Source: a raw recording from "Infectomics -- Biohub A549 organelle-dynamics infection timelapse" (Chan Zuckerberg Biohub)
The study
Live A549 human lung adenocarcinoma cells carrying fluorescent reporters were filmed in 3D on Mantis, a combined label-free and light-sheet microscope, uninfected or infected with dengue or Zika virus (each MOI 5), with 81 fields per condition.

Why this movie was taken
It is one field of the uninfected control, well B2 (no virus or vehicle added), for comparison with the infected wells. It was not chosen for what it shows and may be uneventful. Left panel: fluorescence, green = CAAX-mScarlet (plasma membrane), magenta = H2B-IFP (nucleus). Right panel: label-free phase of the same field, one plane. No channel reports infection. 0.260 µm per pixel; 11 frames, 120 min apart, from 5 h to 25 h after the other wells were infected (taking the archive's 'hours post perturbation' as the first frame). The fluorescence is a projection that may not span the cells' whole depth, shown with gamma 0.7 and fixed contrast; the brightest parts can saturate. Bleaching, drift and focus are not corrected. Fields of one well can overlap, so they are not independent replicates.

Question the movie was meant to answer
How do the shape, arrangement, number and nuclei of uninfected A549 cells change, if at all, over these 20 h?

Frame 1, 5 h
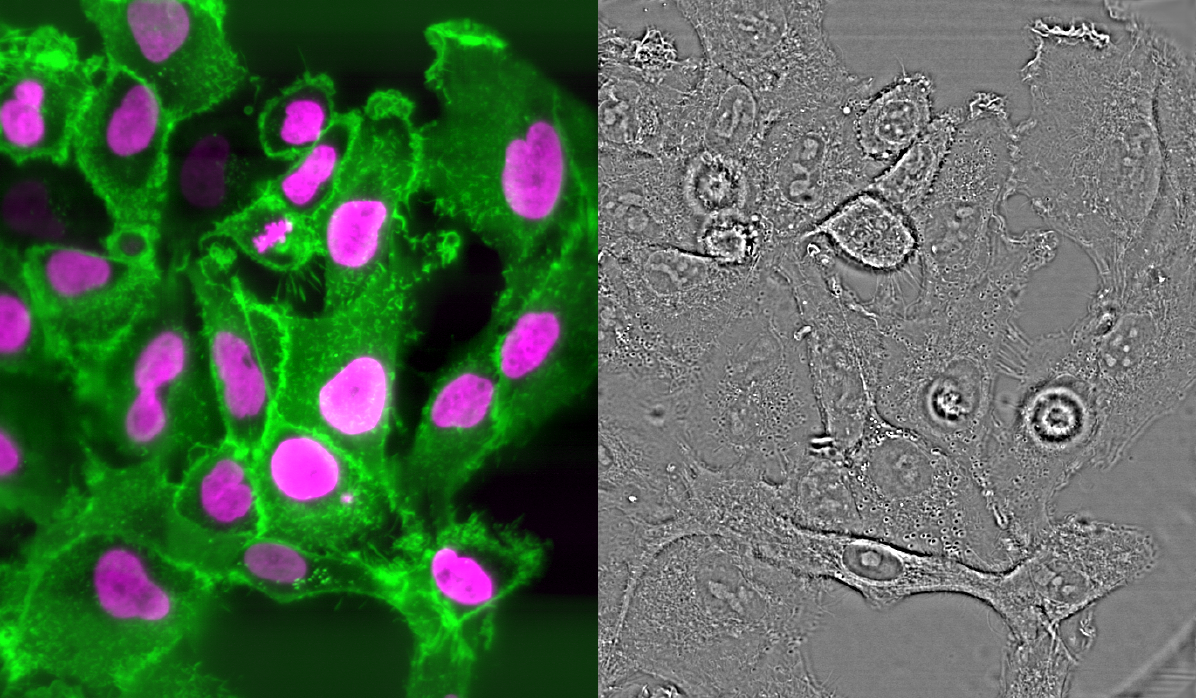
These A549 cells, an epithelial line from a lung adenocarcinoma, form a patchy, subconfluent sheet in which each cell balances adhesion to its neighbours and substrate against crawling and division. CAAX-mScarlet is anchored in the plasma membrane by its lipid tail, so it reports cell borders, ruffles and fine protrusions; H2B-IFP is built into chromatin, so it reports nuclear shape and mitotic stage. With no virus added, this well gives the baseline of growth, movement and spontaneous death against which infected wells can be judged.

At 5 h the population is well spread and cycling, with roughly a tenth of the field still bare. About two dozen nuclei are visible, mostly smooth and oval, and cells bordering open substrate carry ruffled edges, probably sites of protrusion. One cell near the centre is in mitosis: its chromosomes form a ragged, metaphase-like plate, its body has partly rounded, and thin fibres, probably retraction fibres, still tie it to the substrate.

Four rounded, ringed bodies sit on or above spread cells in phase, two of them at upper left and one over a bright nucleus. They are probably loosely attached or dying cells lying partly above the fluorescence projection; one at upper left shows a small CAAX ring around faint H2B.

Two nuclei have very dim H2B, most simply uneven reporter expression. Several are lobed or pinched, and a small H2B-positive body beside one large nucleus is probably a micronucleus. Such irregularities are common in aneuploid cancer lines and need no infection.

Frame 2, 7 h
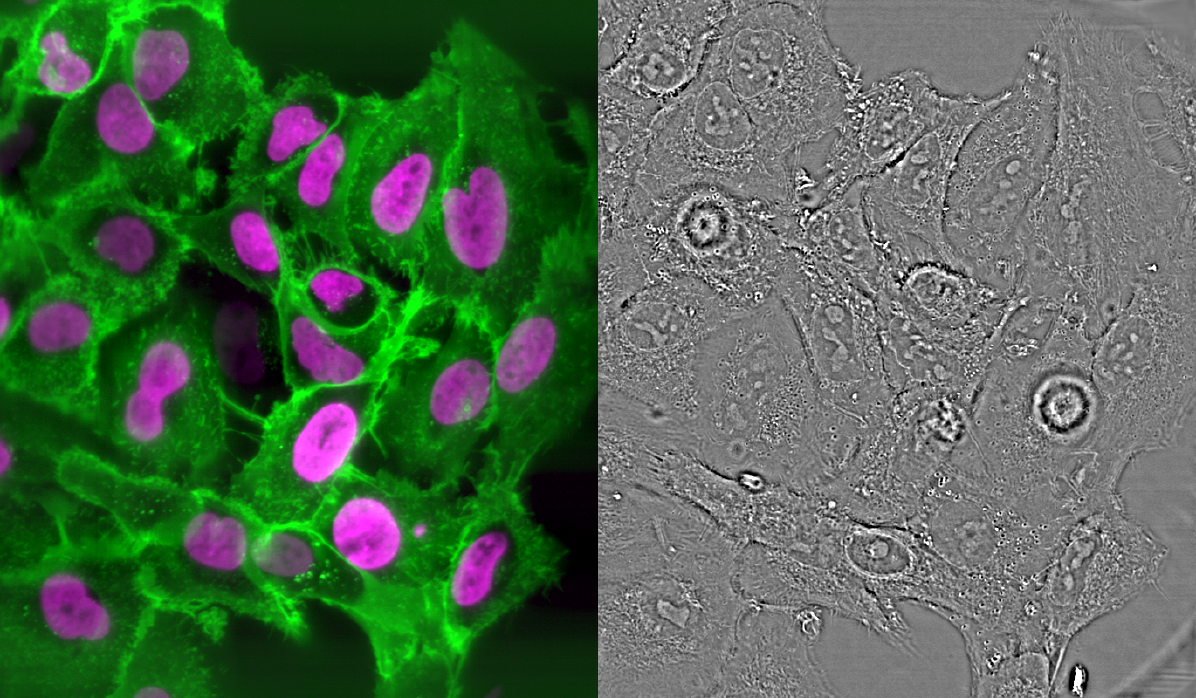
The dividing cell has completed chromosome segregation and cytokinesis, so this control well is producing new cells. Its most likely daughters are the compact oval nucleus near the old division site and a small, irregular nucleus below it. They are separated roughly across the former plate, as a spindle would place them, but the two-hour gap makes this an inference. The second daughter's chromatin has decondensed, yet its body is still rounded, phase-bright and fringed by fine membrane fibres, so it is probably still respreading.

At upper left, one of the two rounded bodies has gone, and a spread cell with a dim nucleus now lies there. No nucleus of that brightness was nearby at 5 h, so a rounded, living cell has probably settled; the other ringed body now lies over it.

Around them the sheet has rearranged. The cell with the large nucleus and micronucleus moved about 23 µm, and its small H2B body travelled with it, strengthening that reading. The gap to the right of centre has closed, probably through crawling and lamellar spreading, with a ridge of CAAX-rich membrane where edges meet or overlap. One large upper-right nucleus has a deep notch, while the long bilobed nucleus barely changed, so irregular nuclei can persist in uninfected cells.

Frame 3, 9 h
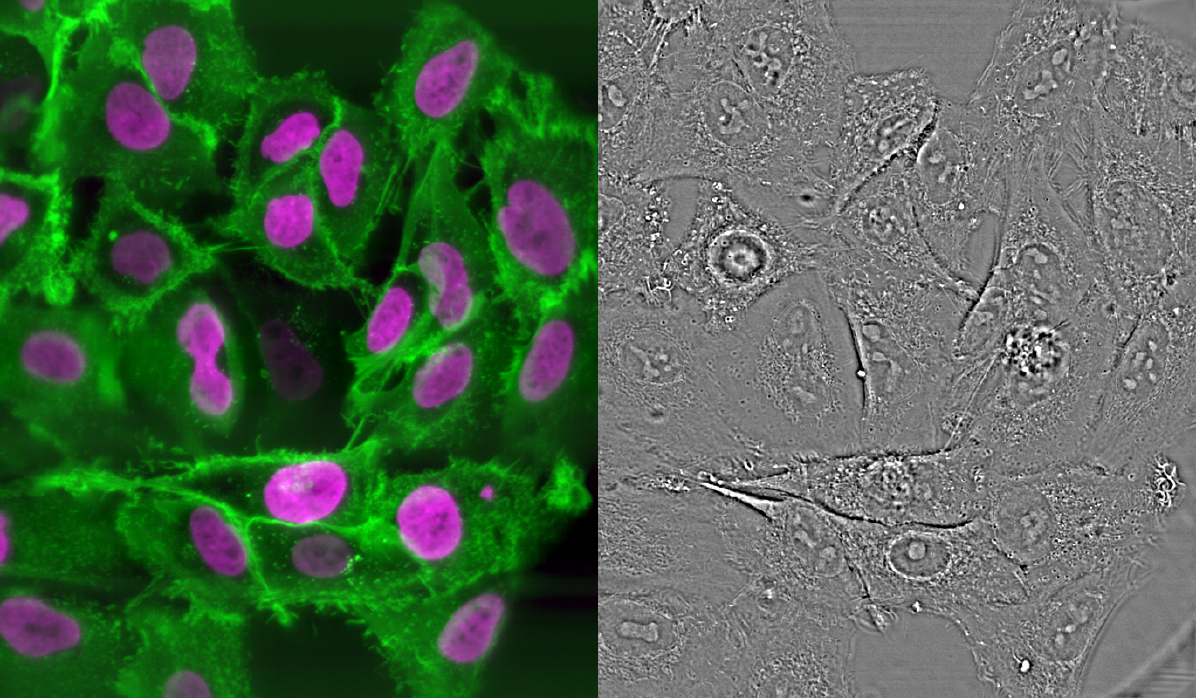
The cells rearrange while the sheet keeps filling its open substrate, and the dividing cell's rounded daughter has finished respreading. Bare substrate in phase has fallen to about 6% of the field, roughly half its 5 h extent. No rounded, phase-bright body remains near the daughter's former position. It is most likely the cell with the compact, now smooth oval nucleus just below and to the right, as expected when a daughter rebuilds adhesions and its nucleus expands, though neighbours moved enough to make tracking uncertain.

Movement is uneven. The micronucleated cell shifted about 16 µm with its small H2B body, while the bright-nucleus cell beside it stretched into a long, tapered shape, probably drawn out between its moving front and an attached rear. Near the centre, CAAX-positive strands span between neighbours and are probably retraction fibres. The CAAX-dark area beside the bilobed nucleus is not bare: phase shows a weakly expressing cell there.

Two of the rounded bodies seen earlier have lost their smooth outline and become granular clumps, one over the bright nucleus and one over a centre-right cell, as dying cells or remnants being taken up might.

The bilobed nucleus stays joined at a waist. The deep upper-right notch has probably become a shallow dent, suggesting reversible deformation. No mitotic figure is visible.

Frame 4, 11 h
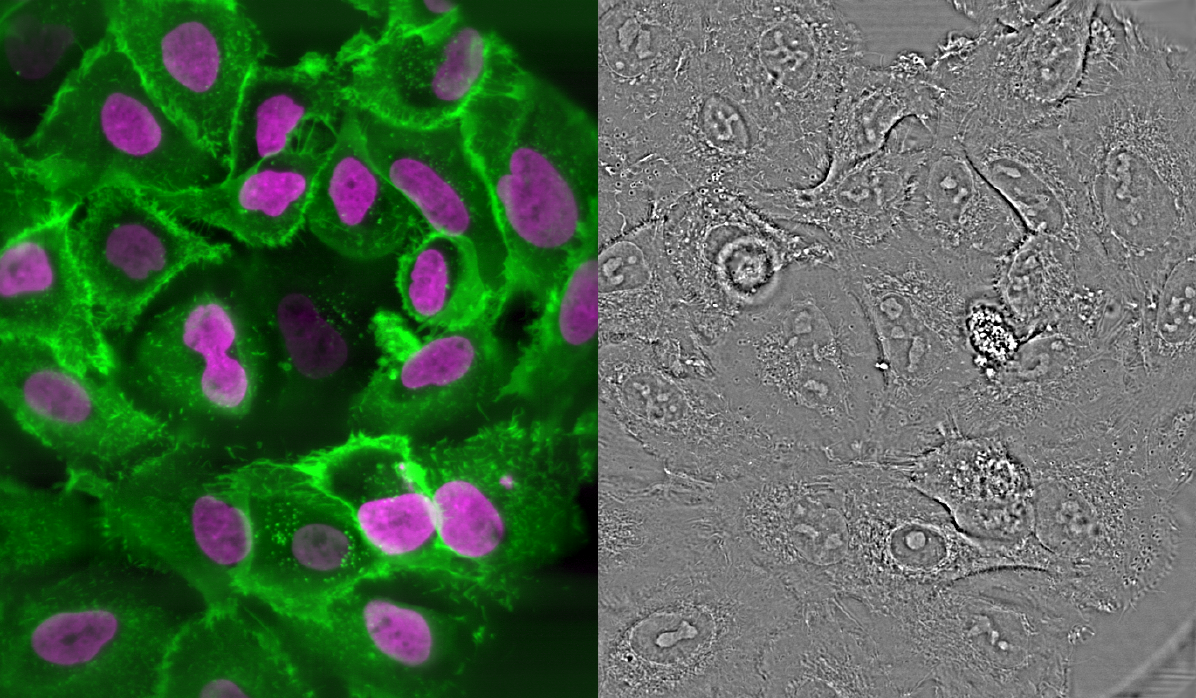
The cells are redistributing rather than multiplying, and gap closure continues: bare substrate has fallen to under 3% of the field. The stretched bright-nucleus cell has lost its long tail and become compact and granular. Its nucleus moved about 25 µm toward the micronucleated cell, until the two nuclei touch or overlap in projection. Fine CAAX-positive fibres fringe its contracted edge, as expected if actomyosin pulled in a rear whose adhesions had released. The phase-granular clump that lay over its nucleus since 5 h travelled with it and now sits beside the nucleus, where H2B-positive specks appear.

Below, a neighbour's nucleus shifted about 19 µm toward a gap that was bare in phase and is now covered by thin cytoplasm, consistent with crawling and lamellar spreading. In the upper trio, one formerly rounded nucleus is now lobed and another tapers, probably deformed by crowding and cytoskeletal tension.

The bilobed nucleus remains joined, so this shape is stable for hours rather than late division. The second clump, near the centre-right cells, is compact and CAAX-rich with only traces of H2B. It was a smooth, ringed body at 5 and 7 h, so a dead or dying cell's remnant is more likely than shed membrane. No mitosis is visible.

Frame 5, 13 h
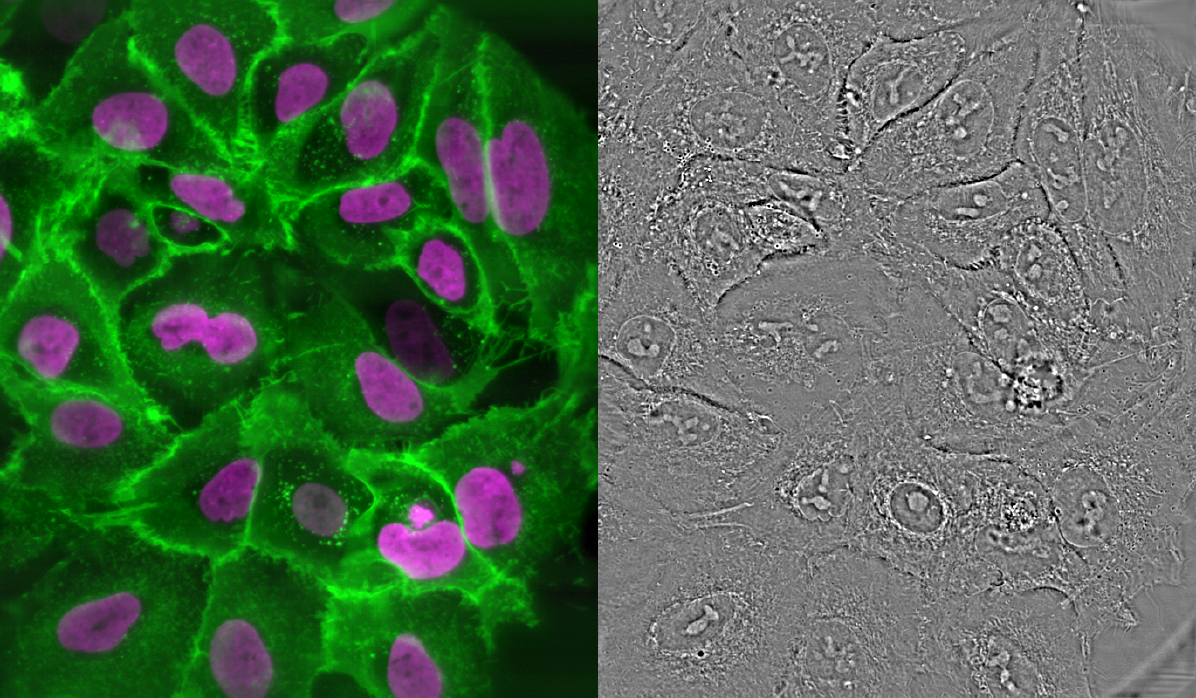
The sheet is closing up as cells slide past one another and spread. The dim-nucleus cell and its brighter centre-right neighbour have swapped sides, the dim nucleus moving roughly 27 µm, so contacts here remain loose enough for neighbour exchange. Lower cells now meet along longer, straighter CAAX borders, consistent with maturing contacts.

The compact bright-nucleus cell has flattened, and its nucleus has become kidney-shaped around a ragged H2B-positive body, where only specks were visible at 11 h. This body coincides with the phase-granular clump that has stayed with the cell since 5 h. Chromatin from an engulfed dying cell is therefore plausible, pressing in the nucleus as it settles; in other epithelial tumour cells, the nucleus of a cell that encloses another becomes crescent-shaped (PMC5624876). The bilobed nucleus turned about 60° while still joined, so both lobes move as one body.

Left of the upper group, the ringed body that lay over the dim-nucleus cell through 11 h has gone. A small CAAX-outlined compartment, granular in phase, now holds a shrunken H2B body about as bright as that cell's nucleus. A rounded cell settling into the sheet is plausible; a dying cell is not excluded. No mitotic figure is visible.

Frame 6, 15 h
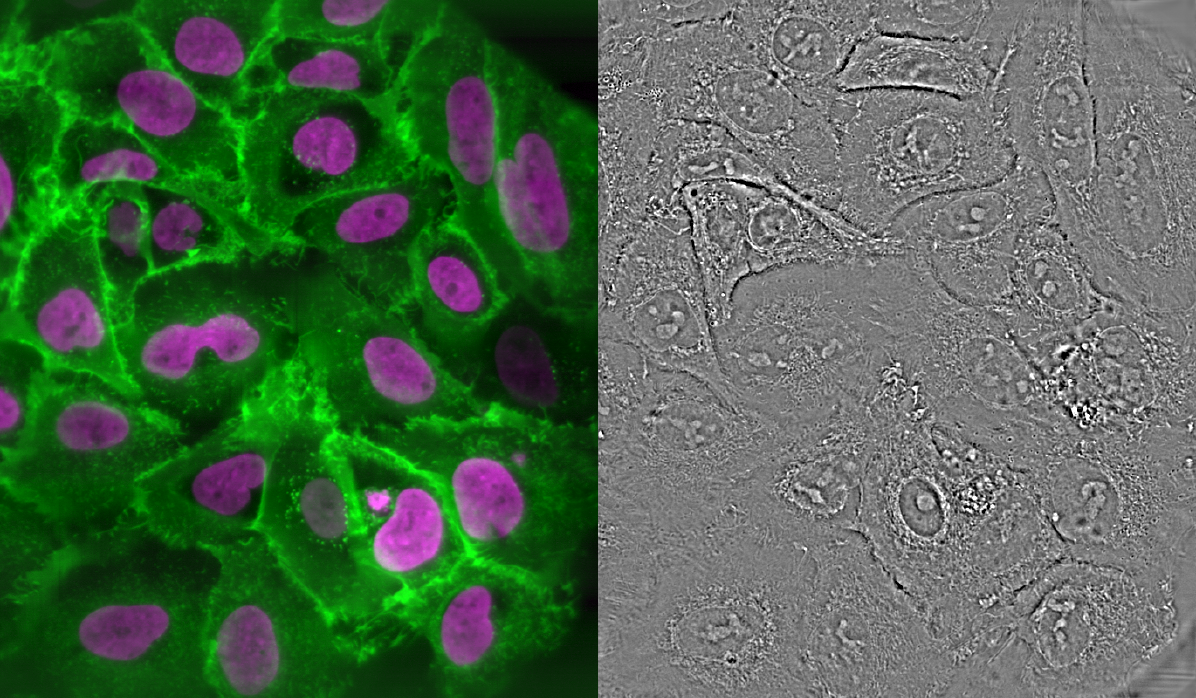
The sheet keeps exchanging neighbours without visible division, and almost no bare substrate remains, so contacts stay remodelable even where cells are crowded. The dim-nucleus centre-right cell moved about 29 µm outward. Phase-dense granules now spread along its side, so the clump belongs to or clings to this cell, as if it were taking up the remnant. The lower-right cell crawled about 17 µm toward its neighbours, replacing a straight CAAX border with a ragged, ruffled one, so that contact was not yet settled.

In the small upper-left compartments, two H2B-positive nuclei now lie on either side of a CAAX boundary, one round and notched with clear internal structure in phase. This favours a living cell that has settled and whose nucleus was partly hidden or squeezed at 13 h over a dying one, although the two may have traded places.

The bright nucleus rotated, and its H2B fragment became compact and stands clear of the indentation. The phase-granular clump moved with it, so the fragment again lies within the clump, favouring engulfed chromatin over a simple micronucleus. The bilobed nucleus bends at its waist but stays joined.

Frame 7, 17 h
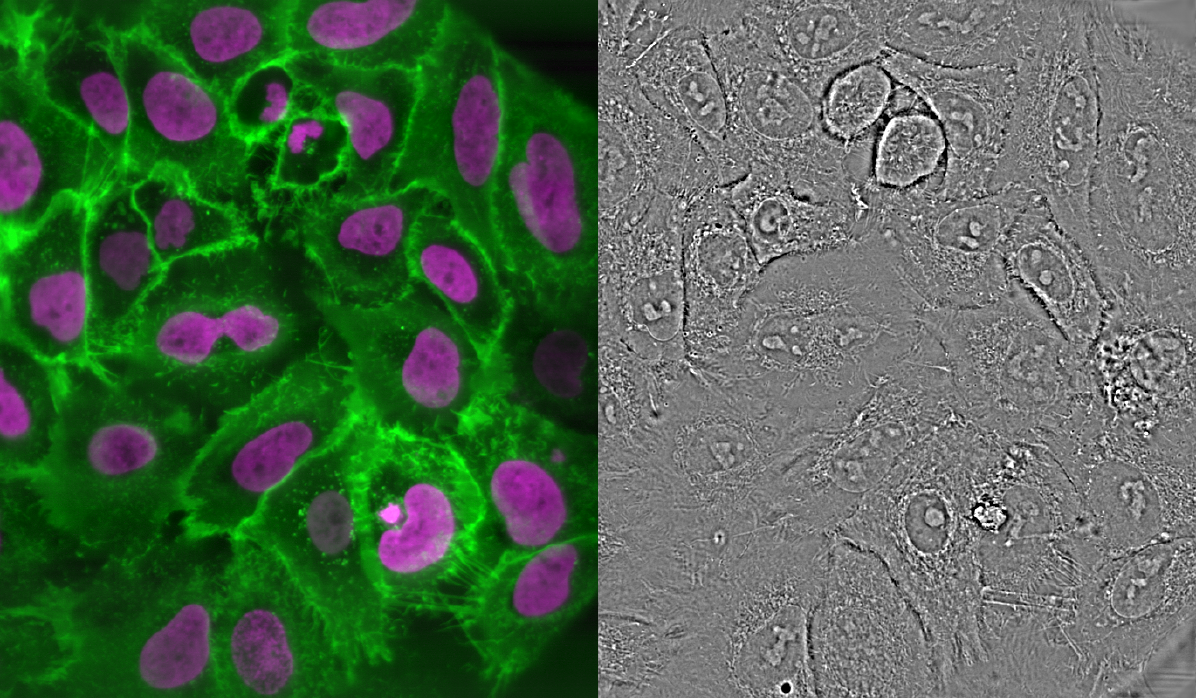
A cell in the upper group has entered and nearly finished mitosis within two hours, so the control sheet is still proliferating. Two rounded, strongly phase-outlined daughters now sit side by side, each with one compact, curved H2B mass and its own CAAX border. Condensed chromatin in separate bodies fits telophase or very early G1. Fine membrane fibres fringe the lower daughter, probably keeping it tethered for respreading. The likeliest parent is the cell with the round nucleus at 15 h, although that requires its neighbour to have moved about 17 µm, so it remains uncertain.

A second cell, at the lower edge, is entering mitosis. Its large oval nucleus has turned coarsely granular and its nucleoli are no longer visible in phase, as in prophase. In an overlapping field of the same well, the same nucleus has already broken up into separate condensed chromosomes.

The bilobed nucleus has narrowed at its waist but remains joined. The two dim upper-left nuclei are still intact, with the left one larger and smoother, further supporting living cells.

The bright nucleus's H2B fragment again lies in its indentation, still within the phase-granular clump. This continues to favour engulfed chromatin over a simple micronucleus, though overlap is possible.

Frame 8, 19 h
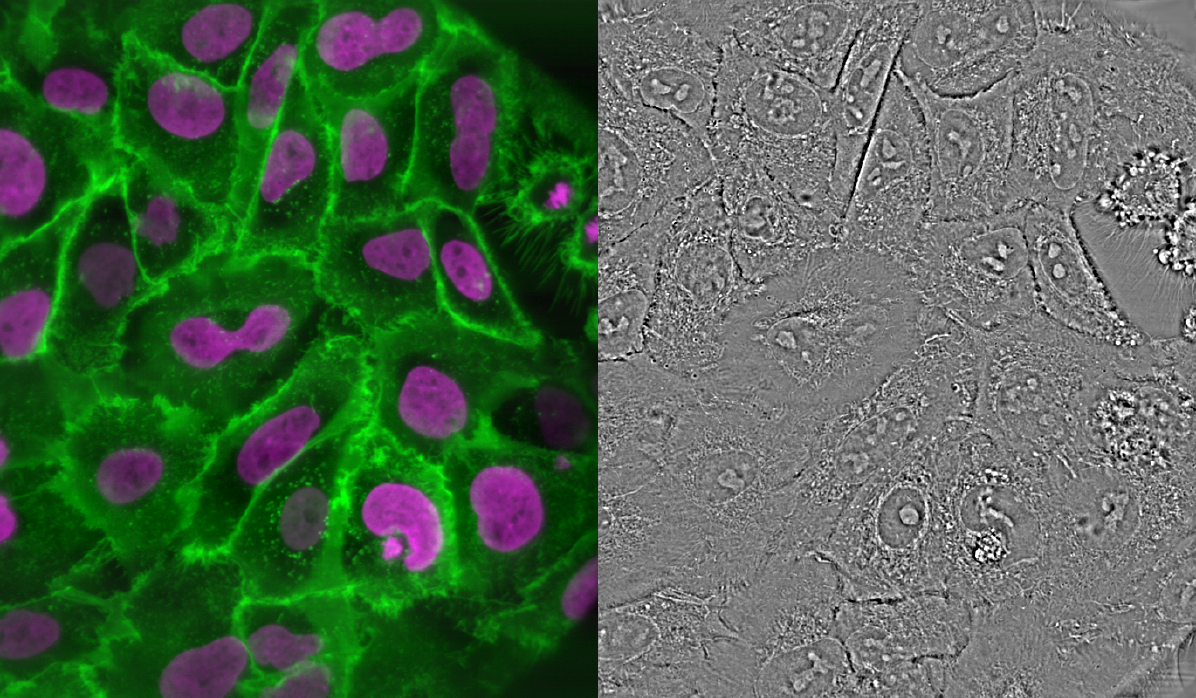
Division is now spread across the sheet. The two upper-group daughters flattened within two hours into narrow, adjoining cells with expanded, smoother nuclei, visible nucleoli and a long, straight CAAX border between them, which suggests rapid rebuilding of adhesions and nuclei. At the lower edge, the prophase nucleus has been replaced by two lobed nuclei on either side of a new CAAX border, so that cell also divided.

At the right edge, the cell with the large notched nucleus is in late mitosis. Two blebbed bodies, each with one compact H2B mass, sit beside newly bare substrate crossed by probable retraction fibres. The overlapping field shows the pair whole, as two rounded daughters with matching, parallel chromosome bars and little blebbing, which is telophase rather than apoptosis. Blebs also form in cytokinesis and spreading (PMC6391022), so here they mark a strained cortex, not death. That field also shows two dim nuclei where the single dim-nucleus cell lay at 17 h, so it probably divided too; the granular clump stays beside one of them.

The bright nucleus now hooks around its H2B fragment, which moved about 10 µm together with the phase-granular clump, strengthening the engulfed-chromatin reading. The bilobed nucleus has drawn out a longer, thinner waist but remains joined.

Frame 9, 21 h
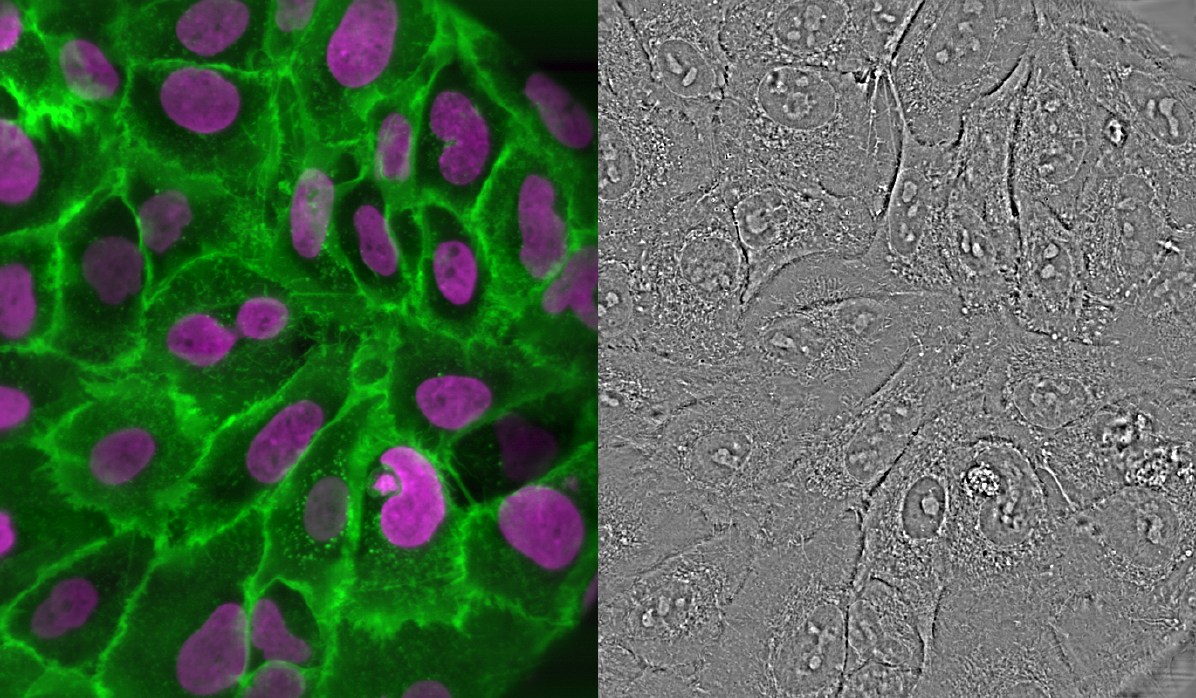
The right-edge daughters have respread and the control sheet has filled the gap beside them. Within two hours their condensed, parallel chromosome bars have become large, lobed interphase nuclei in flat, CAAX-bordered cells, and no condensed H2B mass or detached body remains. In the overlapping field both nuclei are whole, one of them deeply lobed, as early-G1 nuclei often are before they smooth out. The lower-edge daughters also keep separate, lobed nuclei across their shared border. With these additions, cells cover essentially the whole field.

The bilobed nucleus has nearly separated into two rounder lobes, joined at most by a very thin waist. No CAAX border runs between them, so this is not cytokinesis; cytoskeletal forces are probably pinching the nucleus within one cell.

The bright nucleus rotated, and its H2B fragment moved about 17 µm, again with the phase-granular clump. A faint rim around the fragment further supports chromatin held in an engulfed or digestive compartment. No clear mitotic figure is visible.

